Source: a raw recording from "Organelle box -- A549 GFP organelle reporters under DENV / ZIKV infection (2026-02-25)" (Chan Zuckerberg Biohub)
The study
Live A549 human lung adenocarcinoma cells, each well carrying one GFP-tagged organelle marker, were imaged every 6 hours in two uninfected wells, a Dengue-virus well and a Zika-virus well. The collection allows organelle markers and cell form to be compared between conditions.

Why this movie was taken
It is one of nine fields of the Zika well with this marker, not chosen for what it shows, so it may be uneventful. Left panel: GFP-tagged ATP1B3, a plasma membrane marker, as the archive's maximum projection, which may not span the cells' whole depth; gamma 0.7, reduced in size, brightest parts can saturate. Right panel: the same field in label-free phase, reconstructed from brightfield, one plane. Spinning-disk confocal, 0.352 µm per pixel. Only 4 frames, at 0, 6, 12 and 18 h after the first; filming began a few hours after virus was added, exact delay and dose not given. No channel reports which cells are infected. Cells can move, divide or detach unseen between frames. Contrast is fixed; bleaching, drift and focus are not corrected. Fields of one well may overlap and are not independent replicates.

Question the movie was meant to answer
In a well given Zika virus, do the distribution and brightness of GFP-ATP1B3, and the shape, number and attachment of the cells, change over 18 h, and if so how?

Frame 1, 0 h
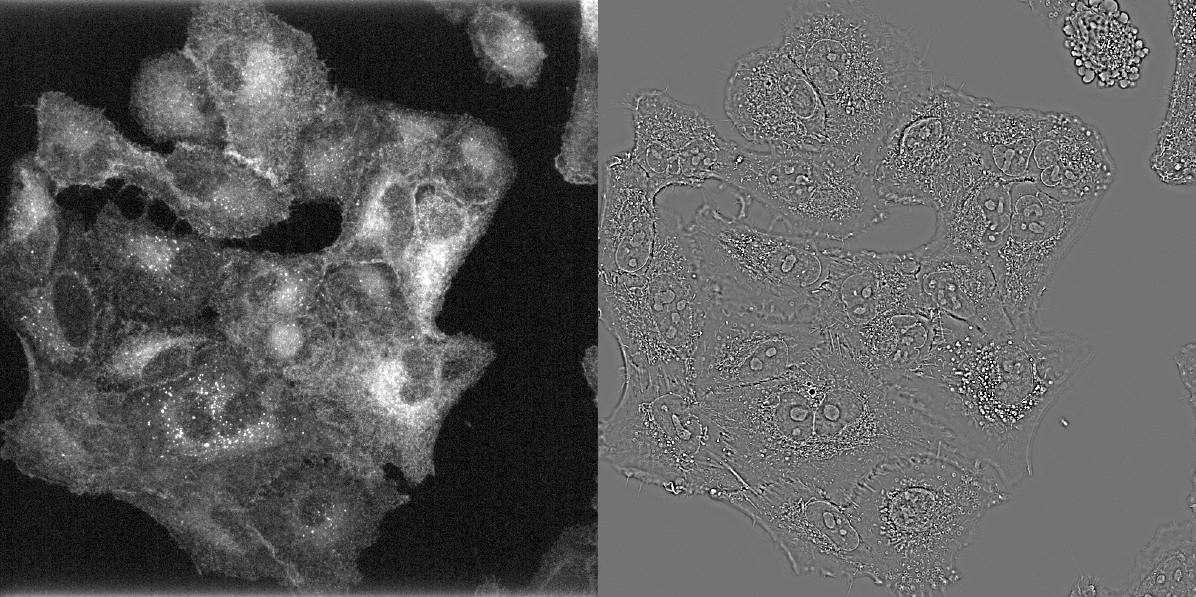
These A549 cells, a lung epithelial tumour line, form a cohesive island around a few gaps. ATP1B3 is the β3 subunit of the Na⁺/K⁺-ATPase. Beta subunits pair with the catalytic α subunit in the ER, helping it fold and travel through the Golgi to the plasma membrane, where the pump maintains the ion gradients behind membrane potential and cell volume. Zika virus replicates on ER membranes and buds into the ER, so it could disturb this supply route or eventually kill the cell.

At the first time point most cells look healthy: they are flat and well spread, with clear nuclei and nucleoli in phase. GFP-ATP1B3 outlines some cell-cell contacts and covers the spread surfaces diffusely, as expected when membrane is viewed face-on in a projection. Brighter pools beside nuclei are probably ER-Golgi cargo plus thicker cell body; most are broad, though one central cell already has a round, compact one about 11 µm across. Scattered puncta, dense in one large cell with two apparent nuclei, are probably endosomes or lysosomes. Expression varies between cells.

Two cells stand out. One outside the island is covered in blebs, yet its GFP outline is angular and still spread, so it may be dying or only blebbing for a time. Another, at the island's edge, is packed with refractile granules or vacuoles. Neither can be attributed to Zika, since infection is unmarked and beaded or granular cells also occur in the uninfected wells.

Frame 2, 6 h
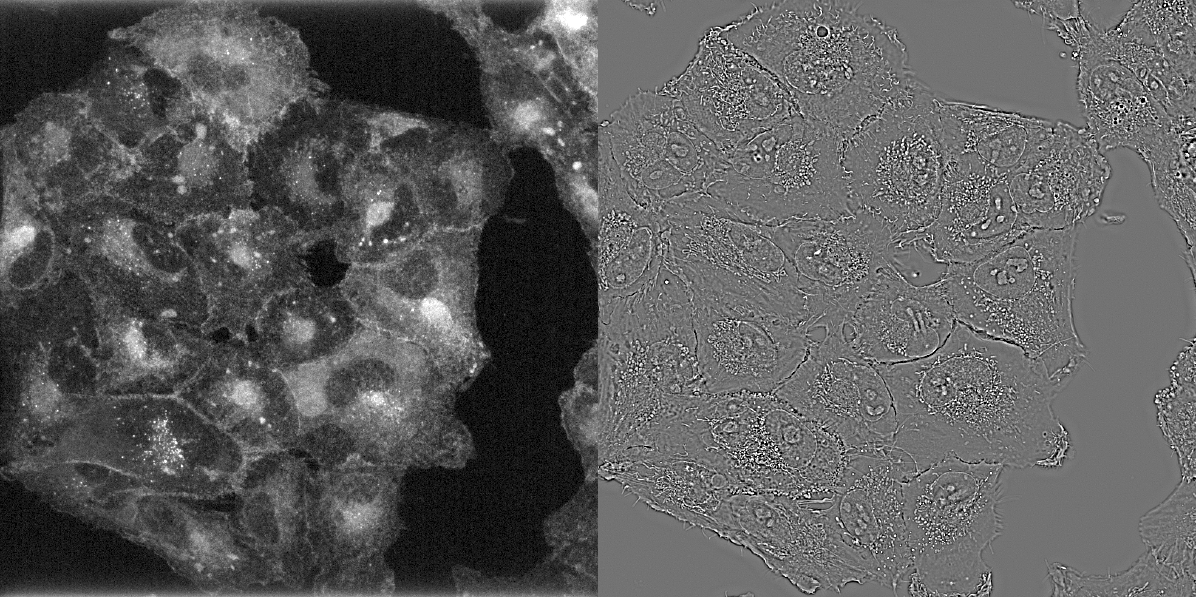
In many cells, GFP-ATP1B3 is now concentrated in a compact body, typically about 10 µm across, beside the nucleus, where at 0 h most pools were broader and more diffuse. Several nuclei curve around these bodies, while the spread surfaces are dimmer (the median signal over cells fell by about a sixth) and contacts keep a thin outline. One reading is that newly made β3 is held in a reorganised ER or Golgi: in HeLa cells, Zika concentrates ER membranes into large perinuclear replication compartments (PMC10754076). Uninfected wells imaged the same way keep broad, soft-edged pools and do not dim over these 6 h, so ordinary Golgi cargo and bleaching explain little of the change. Infection is unmarked, however, and flatter cells could add to the dimming. In the large, apparently two-nucleus cell, probably the same one as before, puncta now cluster centrally, suggesting inward transport of endosomes or lysosomes.

The sheet remains motile and attached. Cells have spread and rearranged, shrinking the large gap, and a neighbouring group now touches the island. The blebbing cell is no longer recognisable, but whether it detached, moved away or spread flat is unknown. No widespread rounding or loss is evident.

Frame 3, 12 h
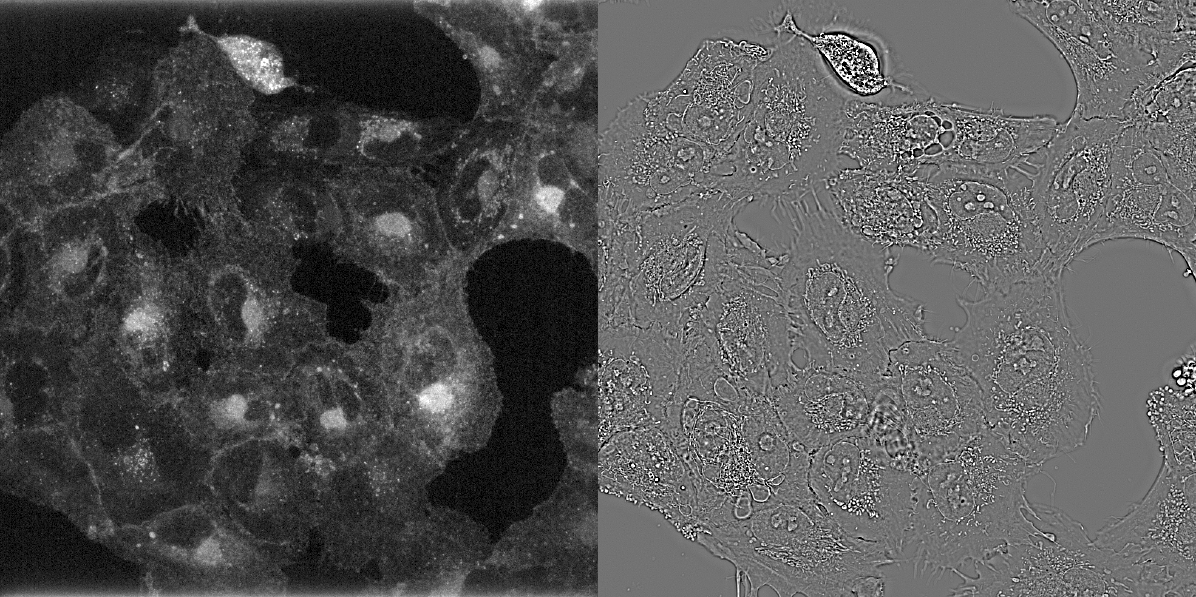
GFP-ATP1B3 is now more sharply divided between dense juxtanuclear bodies and dim, spread surfaces, with many cell-cell contacts only faintly outlined. One cell facing the right-hand gap, probably the same one as at 6 h, keeps its body almost as bright while its surroundings lose about a third of their signal. Bleaching would dim both, and uninfected wells imaged alike have not dimmed, so β3 is probably accumulating inside while less reaches, or stays at, the surface. In phase, the clearest bodies fill a finely textured zone that indents the nucleus and pushes refractile granules to its rim. That suggests a dense membrane territory excluding other organelles, as expected of ER remodelled by Zika, though not every cell has one and thinner spreading could also dim the surface.

Adhesion is being remodelled too. Gaps have opened or widened within the island, some edged with fine projections that are probably retraction fibres, while cells elsewhere have spread to join the neighbouring group. On the upper margin, one cell has contracted into a refractile spindle held by thin tethers; its strong GFP partly reflects thickness. A cell nearby contains large vacuoles, smooth swollen vesicles lie by the two-nucleus cell, and an out-of-focus clump with GFP-positive fragments rests on the sheet, probably remains of a dead cell. These cells may be stressed, possibly by infection, but most stay flat and attached.

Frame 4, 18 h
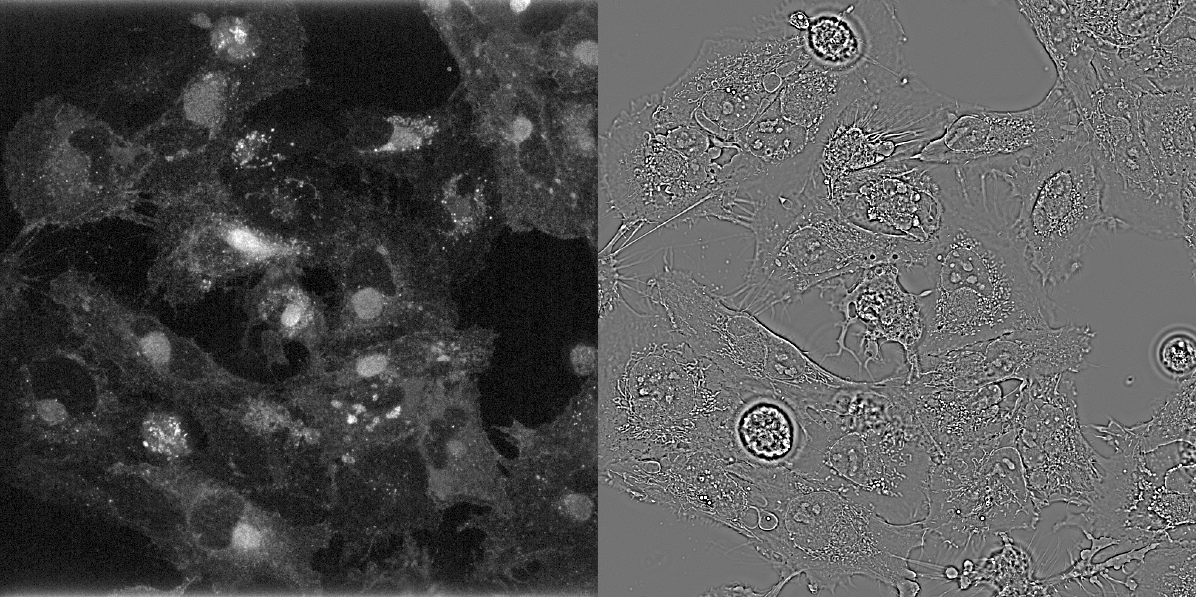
Parts of the island are coming apart: cells pull away from one another, opening gaps at its left and centre and leaving long, thin tethers, probably retraction fibres. A central cell has shrunk to a granular body with ragged arms, yet still holds a compact ATP1B3 body among puncta. Another at the lower margin is retracting with blebs, and one is crowded with rounded vesicles. At least three cells are now spherical, two with GFP-ATP1B3 mainly as internal puncta. One of these sits where the two-nucleus, punctate cell lay at 12 h and the other beside the former spindle, so they are probably those cells. If so, the puncta came before rounding, which favours dying over mitosis, though no later frame settles it. Most cells remain attached.

Smooth, compact ATP1B3 bodies persist in many cells, several fitting into the side of a nucleus within a granule-free zone, while surface and contact signal is fainter still. Their shape, unlike a typical Golgi ribbon, favours β3 held in reorganised ER, as Zika could cause. One cell instead contains coarse clumps, possibly lysosomal or engulfed material.

Over 18 h, then, median β3 signal over cells fell by about 60% and shifted toward internal pools, beginning before adhesion visibly weakened. Uninfected fields imaged alike kept or gained signal, kept bright contacts and grew denser, so bleaching or routine culture stress is unlikely to explain this. The pattern fits progressive infection, but no marker shows which cells are infected.

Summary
ATP1B3, the Na⁺/K⁺-ATPase β3 subunit, is made in the ER, pairs with an α subunit and travels through the Golgi to the plasma membrane. At 0 h these A549 cells formed a mostly cohesive island, with GFP-ATP1B3 on contacts and spread surfaces and mostly in diffuse pools beside nuclei. By 6 h many cells had compact juxtanuclear bodies about 10 µm across, some fitting against curved nuclei, while the sheet remained motile and closed much of its large gap. At 12 h the bodies stood out against dimmer surfaces, gaps reopened, one cell contracted into a spindle and another contained large vacuoles. By 18 h gaps had widened at the left and centre of the island, leaving thin tethers. One cell had shrunk to a ragged body and at least three were spherical, though most stayed attached. Zika concentrates ER in perinuclear replication compartments of 50–300 µm² in HeLa cells (PMC10754076), a range these bodies fit, so β3 is probably retained in altered ER, with stress or death following in some cells. Infection itself was not seen.

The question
Yes for distribution and brightness. GFP-ATP1B3 went from diffuse to concentrated beside many nuclei from 6 h on, while the median signal over cells fell by about 60% in 18 h. Three uninfected fields from two wells kept or gained signal, kept bright contacts and showed no growing set of compact bodies, so bleaching is an unlikely cause. A second Zika field showed bodies and a smaller late fall. A Dengue field also gained some bodies by 12 h and dimmed only by 18 h, so the change may be shared by flaviviruses. Bodies are themselves somewhat dimmer at 18 h, so lower synthesis or higher turnover may add to retention. Shape and attachment changed mainly at 12 and 18 h, through retraction, gaps and rounding, yet cells covered no less of the field at 18 h (about 87%) than at 0 h (78%): local loss of cohesion, not mass detachment. Cell number cannot be judged, because cells entered, left and rearranged. The comparison supports an effect of infection, but few fields and no infected-cell label leave differences between wells possible.

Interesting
1. Compact β3 bodies press into nuclei from 6 h, and in phase the clearest exclude refractile granules. They could be ER gathered around replication sites, possibly with Golgi: in glioma-derived SNB-19 cells the Zika compartment recruits both beside the nucleus (PMC13517270). In HeLa cells large compartments rise from 16 h after infection (PMC10754076); here the exact delay is unknown. The change is clear, its identity probable at best. Co-imaging ER and Golgi markers with viral NS3 or double-stranded RNA, in infected and uninfected cells, would distinguish them.

2. Surface β3 dimmed before the island lost cohesion. The β1 subunit acts as an adhesion molecule between epithelial cells (PMC6770782), so reduced delivery might weaken contacts; both changes might equally follow general stress. The order is moderately supported, causation is a guess. Surface labelling, E-cadherin imaging and β3 knockdown without virus would test it.

3. A few cells collapsed in distinct ways. A two-nucleus cell full of β3 puncta from 0 h was probably spherical by 18 h, one cell had large vacuoles at 12 h, and the ragged cell at 18 h still held a compact body. ER-derived vacuoles mark a paraptosis-like death in Zika-infected cells (PMC9555206), but wild-type A549 cells kept normal confluency for six days after low-dose Zika (PMC7349056), so death here may depend on dose. The forms are clear, their fates unknown. Imaging every few minutes with DNA, lysosome and death dyes would separate these possibilities.

